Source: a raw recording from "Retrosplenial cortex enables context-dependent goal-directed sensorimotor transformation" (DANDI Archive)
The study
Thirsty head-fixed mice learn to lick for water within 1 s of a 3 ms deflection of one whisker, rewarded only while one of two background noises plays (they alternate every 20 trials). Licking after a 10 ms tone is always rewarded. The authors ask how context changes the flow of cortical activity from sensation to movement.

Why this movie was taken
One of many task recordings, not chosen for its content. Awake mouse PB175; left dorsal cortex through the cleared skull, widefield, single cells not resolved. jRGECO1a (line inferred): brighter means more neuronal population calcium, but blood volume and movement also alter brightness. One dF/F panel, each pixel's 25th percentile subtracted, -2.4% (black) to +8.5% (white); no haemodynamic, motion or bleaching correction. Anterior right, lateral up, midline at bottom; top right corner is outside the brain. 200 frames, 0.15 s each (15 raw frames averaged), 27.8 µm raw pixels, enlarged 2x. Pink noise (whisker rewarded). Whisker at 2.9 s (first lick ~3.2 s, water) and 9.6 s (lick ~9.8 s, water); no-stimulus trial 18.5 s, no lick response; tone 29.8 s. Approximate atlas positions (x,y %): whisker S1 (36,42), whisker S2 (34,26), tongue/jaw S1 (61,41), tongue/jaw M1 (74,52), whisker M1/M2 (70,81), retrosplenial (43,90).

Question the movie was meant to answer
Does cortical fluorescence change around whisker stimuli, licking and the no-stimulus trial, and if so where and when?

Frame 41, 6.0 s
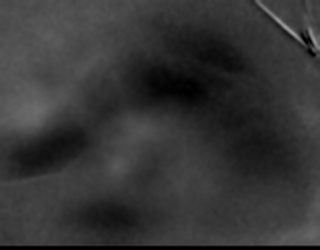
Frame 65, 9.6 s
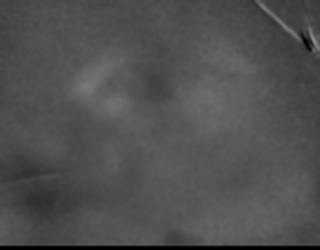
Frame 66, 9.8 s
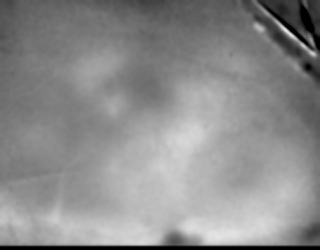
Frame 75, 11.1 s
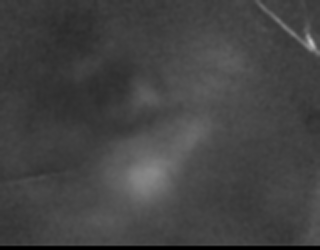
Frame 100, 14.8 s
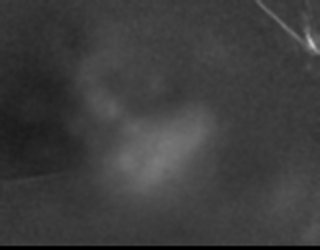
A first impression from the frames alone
Troughs recur in a small set of fixed cortical modules. The frames show retrosplenial troughs at almost one site at 5.8, 6.0, 11.8 and 22.9 s, and nearby at 26.7 s. Visual troughs appear at 7.7 and 12.8 s, and anterior somatosensory-frontal troughs at 6.0, 18.8, 25.5 and 28.1 s. Several have sharp borders against active tissue. The notes stress spreading and changing direction; the recurring sites suggest instead that discrete modules drop out in different combinations, which could look like travel. Inference: shared thalamic nuclei or strong local recurrent circuits may define the modules.

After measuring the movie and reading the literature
Brief cortical dips recur at favoured regions
In this 30-second clip of a mouse's cortex, short local dips in brightness returned to the same retrosplenial spot in at least six episodes, but the areas' ordinary shared fluctuations account for that clustering, and one dip visibly swept across the cortex.

The tests that would decide the mechanism could not be run: whole-session clustering, thalamic or vessel borders, spiking and raw 100 Hz timing. The one runnable test of a special trough process came out against it in this movie.

What is seen: the retrosplenial dip returns to nearly one place (x 34-40%, y 84-88%) in six of six episodes measured, although its deepest point wandered during the last. Visual and anterior somatosensory-frontal dips also recur. Dips typically last about 0.3 s, and 50 of 61 listed trough frames involve a single territory. Favoured sites appear in five of five calcium movies from four mice.

A calcium origin is likely at the retrosplenial and visual sites. In the single tdTomato control they vary about half as much or less and never fall 1.5% below baseline in still frames. The frontal end of the crescent is less secure: tdTomato varies there as much as this movie does, and it can change 1.35% in one frame at the retrosplenial site. No haemodynamic correction was applied.

The recurrence has an ordinary explanation. Maps learned from other episodes or another mouse reconstruct held-out dips (0.86 and 0.87, against 0.46 for random blobs). The deepest dips cluster about six times more than a uniform layout but no more than surrogates keeping each pixel's amplitudes and roughly the shared fluctuations (p=0.71). Against this, one of the other four movies reached p=0.03 and another 0.06, a cruder test showed excess in four of five, and the isolated 22.95 s dip was poorly captured. A weak trough-specific effect is not excluded.

Fixed modules do not explain everything. Most multi-frame components stay within their own radius (75 of 97 over five movies), which favours standing dips. But the one episode viewed frame by frame, 17.55-18.75 s, passes from retrosplenial cortex through the parietal-visual margin and trunk region to a frontal diagonal and the crescent, darkening the places between.

Processing matters. Averaging 15 raw frames can blend successive drop-outs into apparent spread, or make fast spread look stationary. The per-pixel baseline sets what counts as a dip but cannot move a dip between frames. Display clipping flattens the deepest troughs, light scatter softens borders (0.28-0.60 mm), and 30 s gives few episodes.

The source passages read report evoked maps and seed correlations, not single dips. PMC5328594, the nearest paper opened, already describes recurring area-level motifs with depression epochs in awake mice. What remains is a modest description of single troughs; loss of spiking and thalamic or recurrent control are untested.

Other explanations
1. Discrete modules dropping out, travel only apparent (about 14%). For: 50 of 61 trough frames involve one territory; 75 of 97 multi-frame components in five calcium movies shift less than their radius, 14 of 17 here (a weak test, since merged components have large radii). Against: the one episode viewed frame by frame (17.55-18.75 s) passes from RSC through the parietal-visual margin and trunk region to a frontal diagonal and the crescent, darkening the places between (centroids 53,83; 38,70; 36,68; 46,54; 63,48%).
2. Waves with no preferred sites (about 4%). For: that sweep; 22 of 97 components shift more than their radius. Against: clustering above uniform.
3. Blood, vessels or stray light (about 7%). For: no haemodynamic correction; tdTomato also changes by up to 1.35% per frame at RSC, so speed alone does not exclude it; at the frontal site (80,60) tdTomato varies as much as here (SD 1.02 vs 0.82%), and at ANT 2% of still frames fall below -1.5%. Against: RSC and VIS SD 0.55 and 0.43% in tdTomato versus 1.00 and 1.14%, with no still frame below -1.5%; RSC-VIS correlation 0.92 in tdTomato, 0.21 here. One control mouse; vessels not compared.
4. Movement (about 3%). Against: no relation to corner flicker. Body video not available.
Local down states or drowsiness fit the best explanation but need spikes or LFP. Dips are commonest 1-3 s after bright frames here, not in every mouse.

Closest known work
Nearest: PMC5328594 (opened by passages). Same: widefield GCaMP in awake and anesthetized mice; recurring area-level motifs in spontaneous activity; thalamic neurons report cycles of cortical inhibition/excitation with long depression epochs. Differs: spike-triggered averages, not single trough sites.
PMC7179949 (opened by passages): localized widefield components reproducible across sessions and mice, allowed to go negative. No trough analysis.
PMC5401891 (opened by passages): conserved wave motifs involving visual, somatosensory and retrosplenial cortex from anesthesia to awakening. Depolarizing global waves.
PMC10015011 (opened by passages): standing, travelling and complex local waves in awake mouse voltage imaging. Phase patterns, not calcium troughs.
PMC11116703 (opened by passages): ICA components for RSC, visual and somatomotor areas across states. Activations.
PMC4686423 (abstract only): thalamic reticular activation makes spatially restricted slow waves; a possible mechanism, untested here.
A functional-modules paper recalled from memory was searched for and not found, so it was not used.
Left as new: only the description of single calcium troughs returning to one RSC spot.

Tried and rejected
- k-means parcellation of low-only or high-only frames: low versus high, half versus half and even tdTomato agreed similarly (cross-movie ARI with tdTomato 0.39-0.59), so it mostly reports geometry and is no evidence for modules.
- First surrogate test (frame-median subtraction, simple phase randomization): excess dip clustering in 4 of 5 movies; with matched counts and amplitude distributions, 1 of 5 at p<0.05.
- Fixed RSC-to-visual order: lag correlation broad and weak here (0.14-0.29).
- Post-movement timing: not consistent across mice.
- Could not be run: whole-session clustering, atlas or thalamic borders, vessel overlay, raw 100 Hz timing, spikes, behaviour video.

